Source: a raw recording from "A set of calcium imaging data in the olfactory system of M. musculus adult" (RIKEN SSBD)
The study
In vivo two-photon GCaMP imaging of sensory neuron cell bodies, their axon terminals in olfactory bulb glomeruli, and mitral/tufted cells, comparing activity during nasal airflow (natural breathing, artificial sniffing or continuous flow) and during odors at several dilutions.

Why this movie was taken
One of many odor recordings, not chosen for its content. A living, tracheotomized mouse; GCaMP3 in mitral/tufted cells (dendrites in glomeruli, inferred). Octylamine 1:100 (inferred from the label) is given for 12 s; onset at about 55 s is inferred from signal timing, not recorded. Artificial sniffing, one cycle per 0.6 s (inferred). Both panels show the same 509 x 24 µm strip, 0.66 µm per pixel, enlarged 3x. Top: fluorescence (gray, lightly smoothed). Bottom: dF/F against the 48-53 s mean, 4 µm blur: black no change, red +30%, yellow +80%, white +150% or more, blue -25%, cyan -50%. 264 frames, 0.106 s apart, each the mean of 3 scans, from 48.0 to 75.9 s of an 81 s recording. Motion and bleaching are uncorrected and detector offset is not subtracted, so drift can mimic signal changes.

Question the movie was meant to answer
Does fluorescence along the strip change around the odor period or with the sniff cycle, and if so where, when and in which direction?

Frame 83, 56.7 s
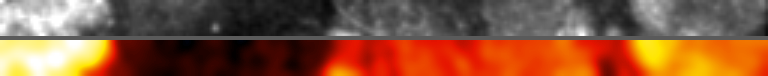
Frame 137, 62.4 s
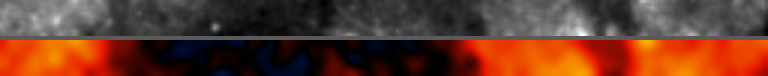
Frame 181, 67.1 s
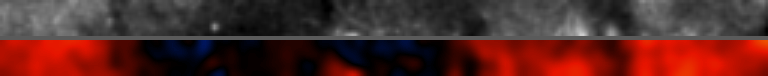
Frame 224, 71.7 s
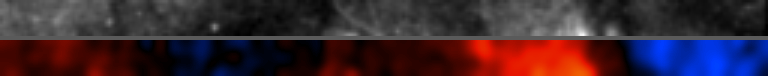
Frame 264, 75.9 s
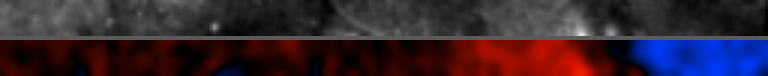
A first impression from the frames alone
The rebound rhythm of the first glomerulus is shifted toward antiphase with its own pre-odor rhythm. Peaks noted at 48.0, 55.2, 55.8, 66.6 and 67.2 s all fall close to multiples of 0.60 s, so its phase held through the odor. Extrapolating predicts peaks near 71.4, 72.0, 72.6, 75.0 and 75.6 s. Instead the glomerulus is bright at 71.7 and 73.5 s, dimmer at 71.9, 72.6 and 75.1 s, and at a trough at 75.6 s. The shift therefore appears after odor end, on a raised floor of 20-30%. It is 0.2 s by the earlier note and possibly close to half a cycle. Inference: this may not be the old excitatory pulse arriving late. A tonically raised glomerulus receiving rhythmic inhibition at the old airflow phase would show dips where it used to show peaks.

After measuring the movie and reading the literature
A glomerulus's rhythm shifts seconds after odor ends
In four of four trials at one spot in a mouse's smell center, the sniff-paced pulsing kept its timing for about three seconds after a 12-second odor, then moved later by 0.17-0.24 s of its 0.6 s cycle while a neighbouring spot's timing stayed put; the cause is untested.

First, what could not be tested: there is no sniff command, no unaveraged scan, no input or interneuron imaging, no odor-free trial. The cause is therefore open. What can be counted is timing in one glomerulus, in four trials of one odor.

G485 pulses with the 0.6 s artificial sniff: 0.601 s before and 0.599 s during octylamine, with phase essentially unmoved (main movie). After odor it climbs again, to about 1.6 times baseline in three trials and 1.2 in one. The reader saw its rhythm shifted toward antiphase. That is confirmed in 4 of 4 trials, but with a delay: lag is within 0.02 s of zero at 68.2-70 s and 0.174-0.239 s at 73-75.3 s. Full antiphase is reached in none. The shift passes 0.1 s at 3.4-4.2 s after the offset fall of a neighbour.

A changed sniff is unlikely. Over the same interval neighbour G340 changes by no more than 0.021 s while G485 changes by 0.16-0.23 s, 4 of 4. G340 itself moved half a cycle at odor end, so it serves as a clock only afterwards; across odor end the evidence is G485's own unbroken phase. G340 and G0 both have late post-odor phases (2 of 3 neighbours), but their rhythms are weak.

Could the processing make it? Three-scan averaging is a fixed operation and cannot delay only the later seconds; a simulated shift loses at most about 10% amplitude. The dF/F panel shows the same lags, and motion is small. The excerpt ends at 75.9 of 81 s, so whether the phase returns is unseen.

Mechanism is less clear than I first wrote. Two fixed-phase components exchanging dominance beat a constant sliding pulse clearly in 2 of 4 trials and moderately in the main one; trial 5 slightly favours the sliding pulse, and a sliding pulse of free amplitude ties in the main movie. Deep amplitude collapse mid-shift occurs in 2 of 4.

The reader's rhythmic inhibition has some support: cycle minima fall clearly faster than maxima in 2 of 4 trials, slightly in a third. Against it, trial 1 shows no asymmetry, no trial has sharp dips, and troughs precede the old peak time by about 0.1 s. I give it 30%.

The nearest paper opened, PMC7378796, reports phase advance during odor in putative mitral cells. A delayed, later shift after odor was not found, but the probable source paper could not be read.

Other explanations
1. Excitation that arrives later, as one sliding pulse or a new late input, about 40%. For: slightly preferred in trial 5 and a near tie with free amplitude in main; lag is 0.17-0.24 s, not 0.3 s; symmetric waveform. Against: amplitude almost vanishes mid-shift in trials 1 and 3, which fits replacement better than sliding.

2. Sniff timing changed, about 5%. For: no command trace; G340 moves 0.30-0.33 s at odor end, so it is a clock only after odor end. G0 also drifts late and G640's weak remnant sits at +0.12 to +0.15 s late in trial 1. Against: from 68.2-70 s to 73-75.3 s G340 changes by -0.021 to +0.007 s while G485 changes by 0.16-0.23 s, 4 of 4 trials, and G485 keeps phase 0 across odor end.

3. Wrong period, about 1%. Against: 48-67 s fixes 1.664-1.6685 Hz, and the phase is flat and then turns.

4. Motion, neighbour bleed or display, about 4%. Against; G340 already has the late phase at 68-70 s while G485 does not.

5. Indicator saturation or slow kinetics, about 1%. Against: old phase is kept at the highest fluorescence, during odor.

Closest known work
Nearest opened paper: PMC7378796 (passages). Putative mitral cells advance spikes from 268.6 to 206.7 ms after inhalation during excitatory odors while putative tufted cells do not; tufted cells hyperpolarize just after inhalation. Same: sniff phase of bulb output changes with odor and with the excitation/inhibition balance. Left as new here: a change after odor end, delayed by 3-4 s, later instead of earlier, in a glomerulus whose phase did not move during odor.

PMC6397952 (opened, passages): responses to concentration steps including OFF-like ones; spike counts per sniff, no post-odor rhythm shift in the passages read.

PMC4672005 (opened, passages): adaptation alters mitral/tufted temporal profiles, within odor exposure.

PMC3610170 (opened, passages): glomerular GCaMP2; apparent offset responses follow sniff bursts in awake mice. Pacing is artificial here.

PMC8059884 (opened, passages): glutamate input including increases outlasting the odorant; no phase reversal in the passages read.

PMC3432043 (opened; keyword search gave no match): respiration-related membrane oscillations.

Not opened (abstracts only): PMC4585128 (habituation after a 30-s odor, reduced peripheral input) and PMC5179112 (respiration-locked excitation followed by inhibition). Patterson et al. 2013 'odor afterimage' (PMC3761593) is not in the open collection.

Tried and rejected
- Sniff-clock change, period error, gamma/saturation: disfavoured.
- Motion and neighbour bleed: disfavoured.
- My earlier pooled argument that an amplitude minimum excludes a sliding pulse: too strong. Per trial it holds clearly in 2 of 4, and trial 5 slightly favours sliding.
- Waveform skew for dips versus rises: no support for dips.
- Envelope slopes: clear in 2 of 4, slight in 1, absent in 1.
- G640 as a post-odor clock: near the noise level (0.003-0.009 against a 95th percentile of 0.004-0.006; not above it in trial 5).
- Post-odor fits of 1.59-1.615 Hz look like a slowed rhythm but are a by-product of the phase turning inside the window (inference).

